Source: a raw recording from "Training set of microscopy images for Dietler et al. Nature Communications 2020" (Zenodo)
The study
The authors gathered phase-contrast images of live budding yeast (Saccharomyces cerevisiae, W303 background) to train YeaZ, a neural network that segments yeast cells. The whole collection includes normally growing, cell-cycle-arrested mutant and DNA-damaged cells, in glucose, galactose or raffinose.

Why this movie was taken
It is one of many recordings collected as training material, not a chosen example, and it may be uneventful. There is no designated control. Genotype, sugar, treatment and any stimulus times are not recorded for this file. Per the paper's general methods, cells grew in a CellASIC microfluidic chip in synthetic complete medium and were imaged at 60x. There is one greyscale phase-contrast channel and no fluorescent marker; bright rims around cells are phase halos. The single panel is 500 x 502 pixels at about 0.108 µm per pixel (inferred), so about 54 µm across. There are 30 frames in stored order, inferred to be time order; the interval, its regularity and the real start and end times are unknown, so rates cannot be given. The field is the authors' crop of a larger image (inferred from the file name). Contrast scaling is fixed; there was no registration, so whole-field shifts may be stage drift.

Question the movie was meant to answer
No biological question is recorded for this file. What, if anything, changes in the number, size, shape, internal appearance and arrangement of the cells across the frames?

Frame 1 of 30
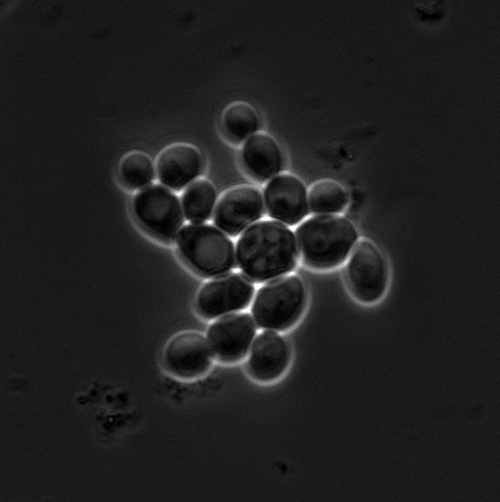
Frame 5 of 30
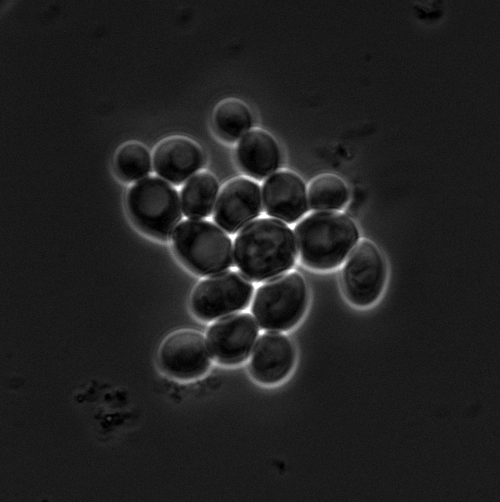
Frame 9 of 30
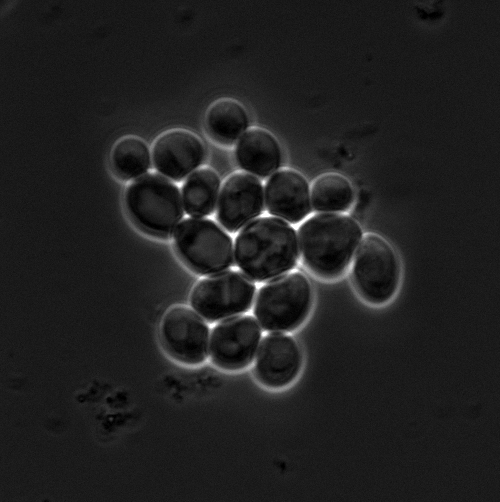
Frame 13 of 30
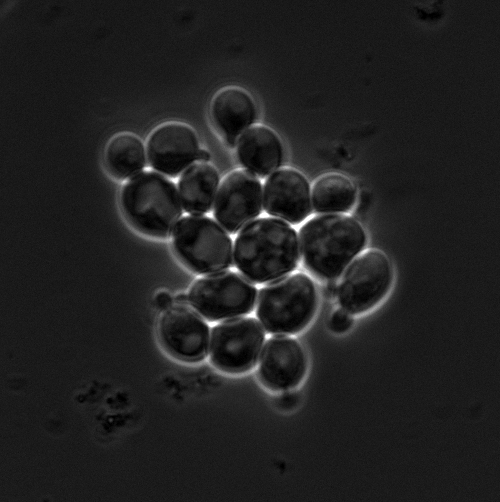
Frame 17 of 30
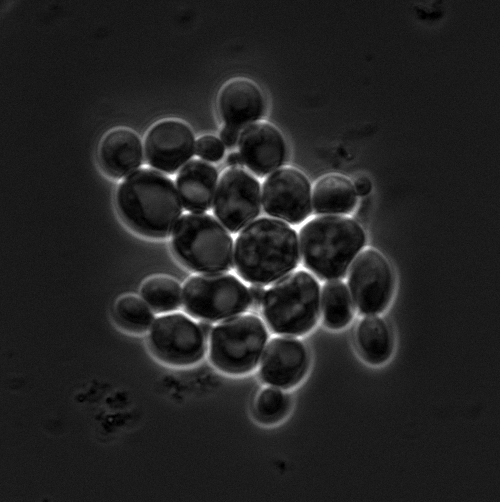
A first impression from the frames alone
No budding for nine frames, then clustered budding across cells of different sizes. Seen: all 18 bodies enlarge with no new bud in frames 1-9. At least six buds emerge in frames 11-13, and about 12 exist by frame 19. Established: asynchronous colonies normally mix budded and unbudded cells, and small daughters bud later than mothers. Inference: a shared arrest and release, conditional cyclin control or a nutrient shift could align Start. The background records none of these. Some of the 18 bodies may have been attached large buds at frame 1, so a common G1 state is not proven.

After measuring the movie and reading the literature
Separate yeast colonies start budding together
In three crops that appear to come from one recording, separate groups of yeast grew without making new buds for ten frames, then 12 of the 22 new buds appeared within three frames, as expected if something shared affected all of them, though what it was is not known.

The cause is untested: no genotype, medium log, frame interval, control movie or cell-cycle reporter is available, and buds were scored by one unblinded eye to about one frame. What follows is the pattern.

The reader's observation holds. In the main colony of 18 bodies, 0 of 14 new buds appear before frame 11, 7 of 14 in frames 11-13 and 12 by frame 19. All 18 bodies are larger at frame 10 than at frame 1. The burst is partial: 11 of 18 bodies do not bud within it and 6 of 18 have no assigned bud by frame 19.

Alone this colony is only moderately unusual, p about 0.01-0.04. The sibling crops are the useful test: they share stage jitter with the main crop, hence one acquisition, but hold separate cell groups. Five of their eight new buds fall in the same window, p about 2e-4, or 0.006 if related buds are counted as half. Pooled, it is 12 of 22, and scoring error weakens that p from 9e-5 to a median of 0.003. This is repetition across cell groups, not across experiments.

Could the recording itself produce it? It is a single plane without projection or averaging. Cropping cannot set budding times, but the crops are the authors' choice. Spacing may be uneven: all three crops change less in frames 1-4 and jump at frame 5, so the length of the wait in real time is unknown. No jump occurs at frames 10-13 in main or crop_1; crop_3's mask is unreliable there. So uneven spacing does not explain the burst.

A shared cue or shared prior state is the best inference, about 80%. Release of a G1-cyclin block fits growth without budding and the laboratory's strains, and coherent budding after Cln2 induction was published in 2008. Several results go against it: the long tail, the unbudded bodies, colony growth that speeds up over the movie, and one old bud and one rod tip that resume growth at frames 8-10. Recovery from starvation or a sugar shift could do all of these. The lack of size order argues weakly against it (12 mothers, p=0.63). I put cyclin release at about 42% and nutrient or loading recovery at about 33%.

The paper passages read do not report this recording's budding. It is a real pattern of a known kind, and the medium log and genotype would settle its cause.

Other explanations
1. Recovery from loading, starvation or a sugar change (about 0.33). For: field-wide timing; main mask growth rises from about 1.2-2% per frame early to 2.2-3.3% late; the crop_1 old bud stalls and then speeds up; a partial response with a tail. Against: all 18 bodies already grow in frames 1-10; published quiescence exit is size-dependent while no size order was detected, with weak power at n=12. Not separable from cyclin release here.
2. Release from another block, such as mating factor, B-cyclin, mitotic or damage arrest (about 0.1). For: the collection includes clb1-6-delta, cdc20-delta and DNA-damaged cells; rod and lobed bud in siblings. Against: most bodies look unbudded; but some may be attached large buds, which no neck marker resolves.
3. Chance or lineage synchrony (about 0.1). For: the main movie alone is moderate (p=0.012-0.036) and related cells are not independent. Against: siblings 5 of 8 in the same window, p=0.006 even when halved.
4. Uneven frame timing (about 0.05 as the whole cause). For: in all three crops the first three intervals change less and frame 4 to 5 changes more. This corrects my earlier statement that change per colony area was constant. Against: no jump at frames 10-13 in main or crop_1, and a gap at frame 5 cannot place buds at 11-13. crop_3 mask area is unusable as a timing check (jumps of 8.2%, 8.1% and -3.3% beside the chamber wall).

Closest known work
Nearest: PMC2194624 (Charvin 2008; opened in passages): cln1,2,3 MET3-CLN2 cells in a flow cell bud coherently after methionine-free pulses, without mother-daughter asymmetry and growing larger. Same: microcolonies, coherent budding, enlarging cells. Differs: known genotype, times and reporters, and tighter synchrony. What is left as new is only this undocumented file, plus one old bud and one rod resuming growth.
PMC2797597 (Charvin 2010; opened in passages): Cln2 pulses trigger budding in G1-blocked cells, weak pulses leave some blocked, and already budded cells rebud with B-cyclin activity inhibited by Sic1-4A. Resembles the partial response and lobed bud; identity unproven.
PMC13721752 (opened in passages): light-controlled Cln2 arrest and release; different trigger.
PMC4016136 (opened in passages): simulation of periodic CLN2 synchrony.
PMC5798409 (opened in passages): quiescence exit depends on cell volume and is heterogeneous; bears on the nutrient rival.
PMC8594939 (not opened; search result): entry into quiescence; lead only.

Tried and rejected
Contour watershed that merged bodies 3 and 10; radial-edge areas that failed on vacuolated bodies; a first bud-area window that clipped the bud; all replaced. Vacuole texture as a field-wide marker at frames 8-11: noisy and inconsistent between cells, rejected. Constant frame spacing: not supported, because of the frame 4 to 5 jump. Searches on DNA damage, carbon-source shift and re-growth from existing buds gave no exact match.

